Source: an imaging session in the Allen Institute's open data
# Inhibitory cells in visual cortex answer the same pictures differently when a mouse runs

This mouse was meant to lick for water whenever a picture changed. It did so on 7 of 313 chances, and earned its last reward 13 minutes in. It spent the hour starting and stopping on its running disc, about 200 times, while the same eight pictures kept flashing. That left an unplanned experiment, with identical pictures delivered to one patch of cortex in two behavioural states that alternated every few seconds.

Running is usually described as a volume control for visual cortex, and here it did raise the activity of most inhibitory cells. It also changed which pictures those cells preferred. The two effects kept different time. When the mouse stopped, the preferences switched back within half a second, while the raised calcium signal took three to four seconds to drain away. The switch may originate in the brain or in the eye, and this session cannot settle which.

## The circuit and the experiment

Inhibitory neurons in the primary visual cortex fall into a few families, known from other work. Parvalbumin (PV) cells pool the activity of nearby excitatory neurons and inhibit their cell bodies. Somatostatin (SST) cells inhibit dendrites. VIP cells mainly inhibit SST cells, and so can release excitatory neurons from inhibition. Neurogliaform cells, common in layer 1, spread a slow and diffuse inhibition.

In this male mouse, four and a half months old, all of these families were targeted with the calcium indicator jGCaMP8s. The label does not tell them apart, so any family name given below is an inference. A two-photon microscope followed 582 cell bodies about 11 times a second, in eight stacked planes 400 µm wide. The planes lay 36 to 292 µm deep, spanning roughly layers 1 to 3. Cells that seemed to appear twice were counted once. Activity is given as ΔF/F, the percentage rise in a cell's fluorescence above its baseline.

A natural picture appeared for a quarter of a second every three quarters of a second, with grey in between. It repeated several times and then changed, and 203 flashes were left out. The pictures were the protocol's second set, which is normally introduced after training on a first. Five minutes of grey screen came before and after the task, and a short repeated film closed the session. The mouse ran for 55% of the task, at a median 44 cm/s. A typical run and a typical pause each lasted about six seconds. No pupil or eye measurements were available, so the effects of running include those of the arousal that comes with it.

## Running lifts almost the whole inhibitory population

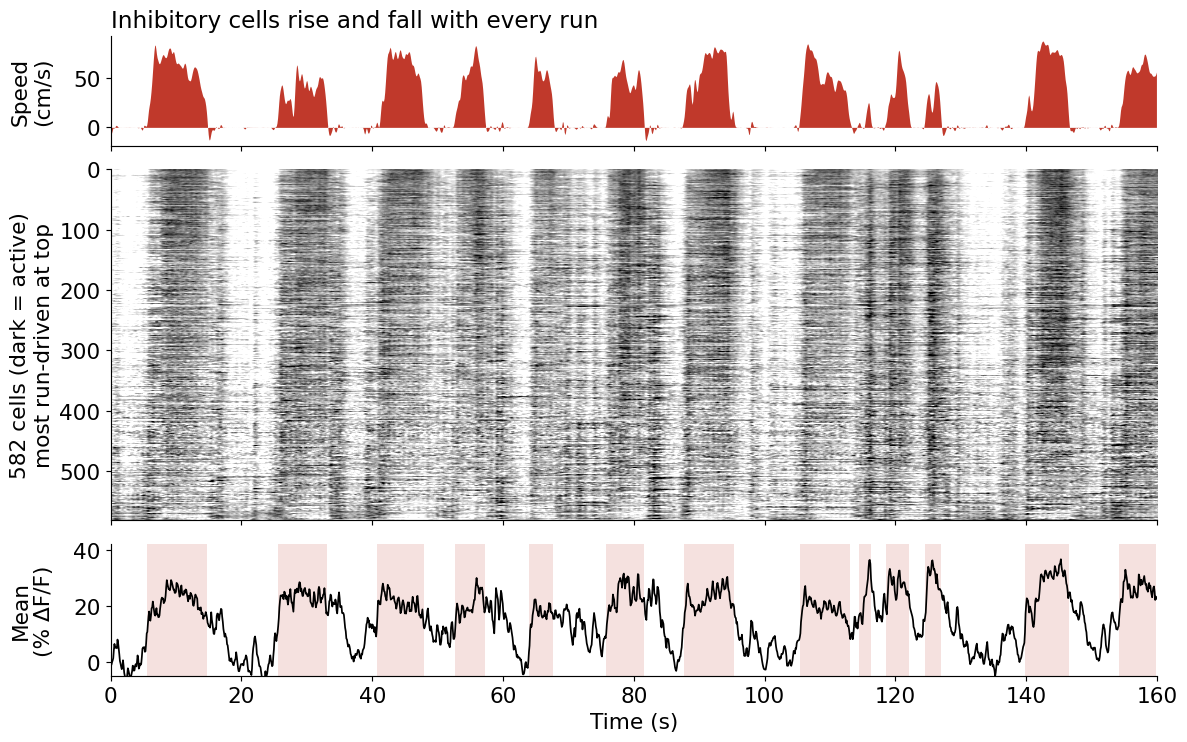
The figure shows under three minutes of the task, with runs shaded in the bottom trace. Of the 582 cells, 499 (86%) were more active during running than chance alignments of the two records would allow. Mean activity rose from 7% ΔF/F in stillness to 24% in running. Brain movement is an unlikely cause, since a shift of focus should dim some cells as it brightens others, and 98% grew brighter in the uncorrected signal.

Above 20 cm/s the cells cared little about speed. They averaged 26% ΔF/F at 20–35 cm/s and 28% at 50–65 cm/s. Time spent running mattered a little more. In runs longer than 20 seconds, the population lost roughly a sixth of its extra activity between the first several seconds and the 14th to 19th, at nearly constant speed. A decline appeared in 20 of 24 such runs, although the two longest runs began low and did not fade.

Only 27 cells were suppressed by running, and 24 of them lay at 236 µm or deeper. The count is uncertain, because just 12 showed the suppression before the glow of surrounding fibres was subtracted.

Broad recruitment during vision agrees with earlier work on PV, SST and VIP cells (Pakan et al., 2016). Acetylcholine is a plausible driver. Cholinergic axons in visual cortex signal whether a mouse is moving better than how fast (Yogesh and Keller, 2024), as these cells did. The deep exceptions might be the basket-type PV cells reported to prefer rest (Bugeon et al., 2022).

## Running also reorders the cells' picture preferences

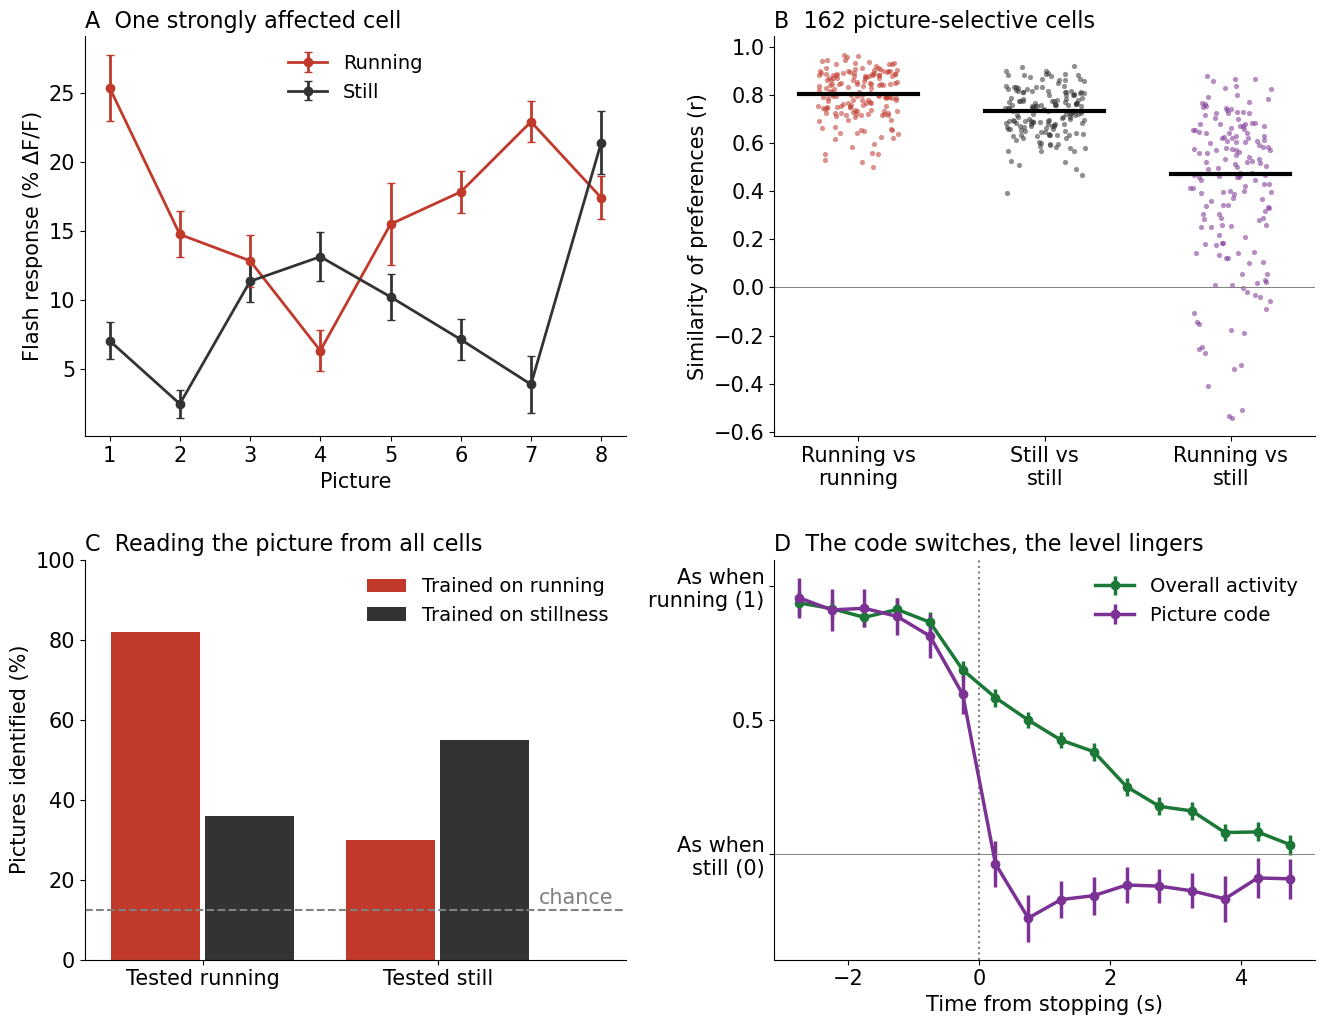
A volume control would enlarge a cell's responses to all eight pictures and leave their order intact. That is the classic result for orientation tuning (Niell and Stryker, 2010). Many cells here did something else. The cell in panel A, an extreme case, answered picture 7 strongly during running and barely at all in stillness, while its response to picture 4 moved the opposite way.

In all, 162 cells distinguished the pictures reliably in both states (panel B). Their preferences were repeatable within a state. Separate sets of running trials agreed with a median correlation of 0.81, and separate sets of still trials with 0.73. Between running and stillness, agreement fell to 0.47. For 83% of these cells, agreement between states was lower than agreement within either. About a quarter of the selective cells kept the same favourite picture across states, against just over half across separate sets of trials within a state.

The reordering was partial, but large enough to mislead a reader of the population (panel C). A linear readout that learned the cells' responses during running identified the picture on 82% of new running flashes, where chance is 12.5%. On still flashes, which evoked responses about half as large, it managed 30%. The information had not simply vanished, because a readout that learned from stillness scored 55% on those flashes. That readout in turn scored only 36% during running, when the responses were at their most informative. The two codes did not conflict, however. One readout trained on both states reached 82% in running and 53% in stillness.

Several dull explanations fail. The focal planes drifted by 5–9 µm over the session, yet preferences agreed well between the early and late parts of the task, at 0.82 for running and 0.78 for stillness. Fast and slow running gave matching preferences (0.82). So did moments of high and low background activity within a state (0.85 and 0.79), which argues against saturation of the indicator. The gap between states remained when flashes near licks were left out, and when all 582 cells were included. It was also present in the cells' uncorrected fluorescence, and more weakly in the surrounding mesh of inhibitory fibres.

## At a stop, the preferences switch faster than the activity level

Each flash response can be placed on a scale from 0, the still pattern for that picture, to 1, the running pattern. Overall activity can be scaled the same way. In the first half second of a run, the pattern had already reached 0.77, and overall activity rose about as quickly. The two parted at stops. In the first half second after a stop the pattern was back at zero, while overall activity still stood at 0.58 (panel D). Between 0.5 and 2 seconds after stopping, the pattern slightly overshot, to −0.19, and activity remained at 0.43.

Slow clearance of calcium may account for up to half of that lingering activity, so the stops alone would be weak evidence for two processes. Fluctuations within each state separate them more clearly. In the quietest quarter of running moments the cells averaged 15% ΔF/F, yet the running pattern was fully present, at 1.03. In the most active quarter of still moments they averaged more, 18%, yet the pattern stayed at zero. The picture code followed whether the mouse was moving, largely regardless of how active the inhibitory cells were.

What could switch so cleanly? My leading guess is the eye. If this mouse held its gaze, or its eyelids, differently while running, each receptive field would receive a different part of each picture. Preferences would then change abruptly and reversibly, with no change in cortical wiring.

One observation fails to support that guess. A shift of gaze should slide the map of picture preferences across the cortex, and the difference between states matched such a slide no better than chance did. Eight pictures and 400 µm of cortex make this a weak test. The alternative is a fast movement signal that reweights the cells' inputs. Running is known to affect responses to large and small stimuli differently in different inhibitory families (Dipoppa et al., 2018), which could reorder responses to natural scenes. Under either account, a neuron downstream received a different inhibitory pattern for the same picture on the screen.

## Upper cells fill the gaps and deeper cells follow the flashes

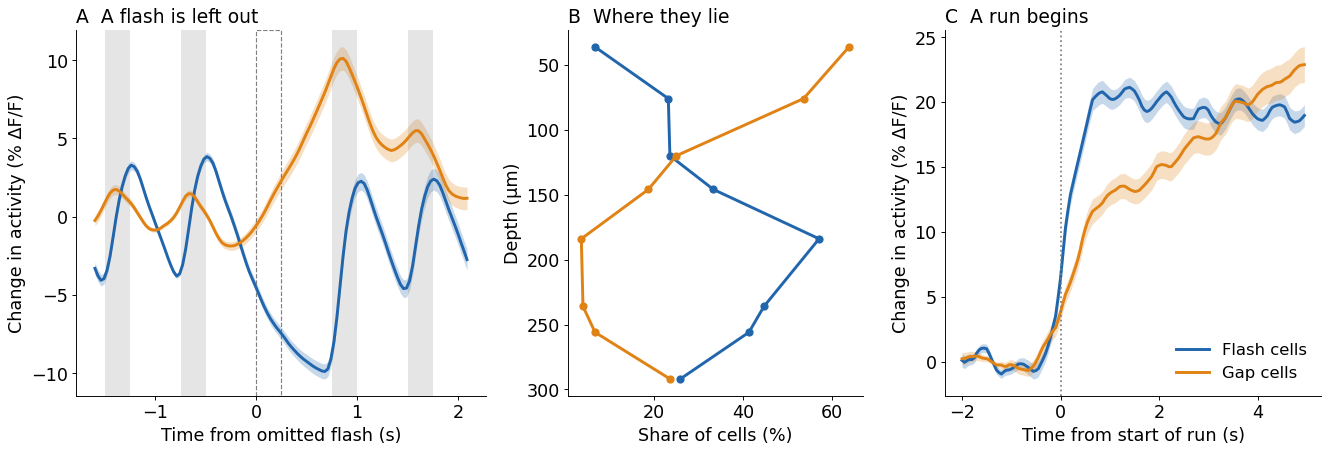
Most cells (81%) rose at least briefly after a flash, but omitted flashes exposed two opposed behaviours (panel A, where grey bars mark flashes). One group of 184 cells, here called flash cells, rose with each picture and sank when it failed to come. Another 145, the gap cells, climbed through the omission by an average of 8% ΔF/F. The remaining 253 met neither definition, and the two groups are best seen as the ends of a continuum. A cell's omission response was highly repeatable, with a correlation across cells of 0.96 between alternate omissions.

The groups took turns within each cycle. Flash cells reached half their peak a median 93 ms after picture onset and peaked near 260 ms, with no clear ordering by depth. Gap cells peaked at about 90 ms and then fell while the picture was still on. They began climbing again about a quarter of a second before the next flash was due. If it never came, they continued almost in a straight line. The climb was more than twice as large during running as in stillness, 11.6% against 4.9%.

Depth sorted them strongly (panel B). Gap cells made up 58% of the cells at 36–76 µm and only 5% at 184–256 µm, where flash cells made up 47%. Unexpectedly, gap cells returned in the deepest plane, forming 24% of the cells at 292 µm. That second tier rests on one plane. It was imaged simultaneously with the shallowest, but its gap cells did not share the fast fluctuations of the cells above them, so leakage of signal is unlikely.

Gap cells resemble VIP cells, which ramp between familiar pictures and through omissions but are driven by novel ones (Garrett et al., 2020). If they are VIP cells, the circuit treated these pictures as familiar, and the ramp needed no task performance. So shallow a group probably also includes layer 1 types. Flash cells had larger cell bodies, a median 163 against 128 µm² in cross-section, and are plausibly PV and SST cells. The ramp need not be a signal of surprise, since it starts before anything is missing. Recovery from suppression by the last picture would suffice, in line with electrical recordings in this task (Nitzan and Buzsáki, 2025).

## At the start of a run, flash cells surge and gap cells build slowly

Both groups began to rise a few tenths of a second before a run got under way, the gap cells if anything first. They then climbed at different rates (panel C). Among cells that rose at the start of a run, flash cells were halfway to their peak after a median 0.20 seconds, and gap cells after 0.65 seconds. More than a second was needed by 39% of gap cells and by only 3% of flash cells. Much of the difference arose because gap cells added a slow second phase, and were still climbing five seconds into the run.

The speed of the rise was a stable property of the cells, with a rank correlation of 0.86 between alternate runs. The lag also held among cells at similar depths, except in the deepest plane.

Two results limit its meaning. Gap cells have slower calcium signals generally, and allowing for this shrank the lag to 0.15 seconds or less. The lag also nearly vanished on the grey screen, although only ten suitable starts occurred there. One possible mechanism is that running strengthens visual drive, or moves the eye, exciting flash cells that briefly hold the gap cells down. In a well-known model, running first excites VIP cells, which then release the rest of the circuit (Fu et al., 2014). The early start of the VIP-like cells is compatible with that model, although calcium signals at this speed cannot establish which cells fire first.

## The same division persists with nothing on the screen

On the grey screen the gap cells behaved as though in one long omission. Comparing running with running, 78% of them were more active on the opening grey screen than in the first minutes of the task, while 91% of flash cells were less active. The closing grey screen gave 74% and 87%, so steady drift cannot explain the contrast. The more a cell climbed during a single omission, the more it favoured minutes of grey, with rank correlations of 0.67 and 0.59 for the two periods.

The groups also fluctuated partly separately without any picture to separate them. On the closing grey screen, with running accounted for, pairs of gap cells correlated at 0.21 and pairs of flash cells at 0.17. Mixed pairs correlated at only 0.09, a difference that depth did not explain. Pairs that fluctuated together on grey tended to do so around their average responses in the task too, and the two patterns correlated at 0.56. Shared inputs within each group probably maintain the division, though unmeasured arousal could contribute. The mixed pairs were not anticorrelated, so any mutual inhibition was outweighed by common drive or shared background glow.

Pictures mattered for the effect of running as well. On grey, flash cells kept a little under half of the lift that running gave them late in the task, whereas gap cells kept about two thirds. This rests on just 44 seconds of stillness. It fits the idea that flash cells inherit much of their lift from visually driven neighbours, while gap cells receive the state signal more directly.

## The response to change outlasts the mouse's interest

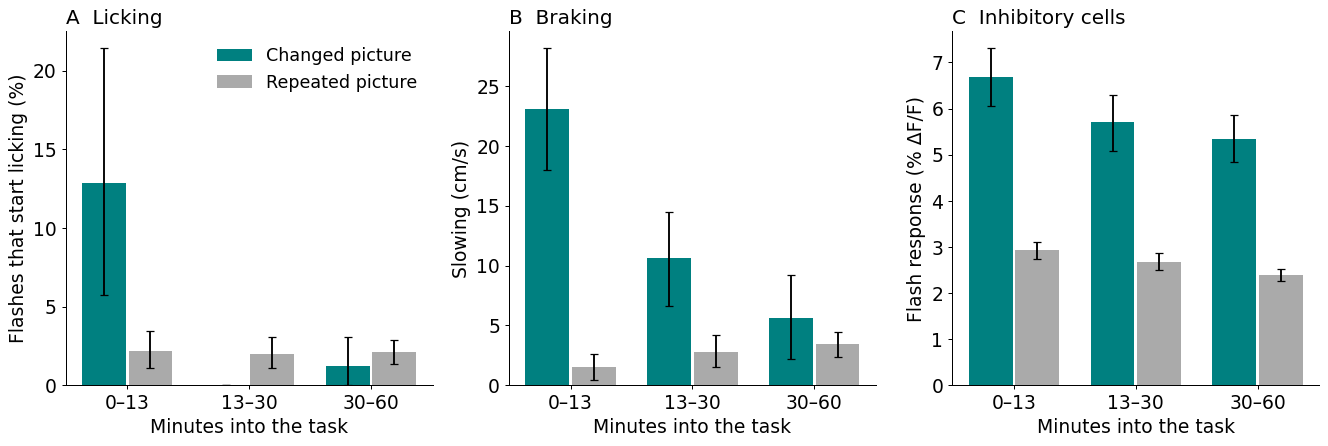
The mouse never worked well. Even in the first 13 minutes it caught only 7 of 65 chances, and five of those rewards drew no further lick, so it may have cared little for the water, or the sensor may have missed licks. What interest it had faded in two stages. After minute 13 stray licking continued, but only 2 of the remaining 248 changes were followed by a prompt lick, no more often than for repeats (panel A). Its legs kept reporting changes for longer (panel B). In the first 13 minutes, a change made the running mouse slow by 23 cm/s within about half a second, against 1.5 cm/s for a repeat. From minute 13 to 30 it still slowed by 11 against 3 cm/s, without a single prompt lick. In the last half hour the difference was no longer reliable.

The inhibitory cells carried on throughout (panel C). Seventy percent responded more to a picture when it had just changed than when it was repeating. The population's response to a change was 2.3, 2.1 and 2.2 times its response to a repeat in the three periods, although both responses shrank by about a fifth. Even in the last half hour, the population pattern ranked a change above a repeat in 94% of comparisons. Braking did not create the signal, which was also present when the mouse stood still.

Release from adaptation is the simplest mechanism, since a new picture would find its incoming synapses rested. The extra response of flash cells was gone by the second showing of a picture. An unchanged picture arriving after an omission also raised them strongly, by 9.5% ΔF/F against 9.2% for a change, but it started from a lower level and peaked no higher than an ordinary repeat. Allowing for the decay of calcium, that one skipped flash restored roughly half of the extra response that a change produced.

Why this one mouse worked so little is unknown, and the early braking shows that it could see the changes. Its visual cortex went on registering them to the end, so the failure to act probably arose further downstream. Over the same hour, whether the mouse was running mattered far more to these inhibitory cells than the fading of its slight interest in the task.

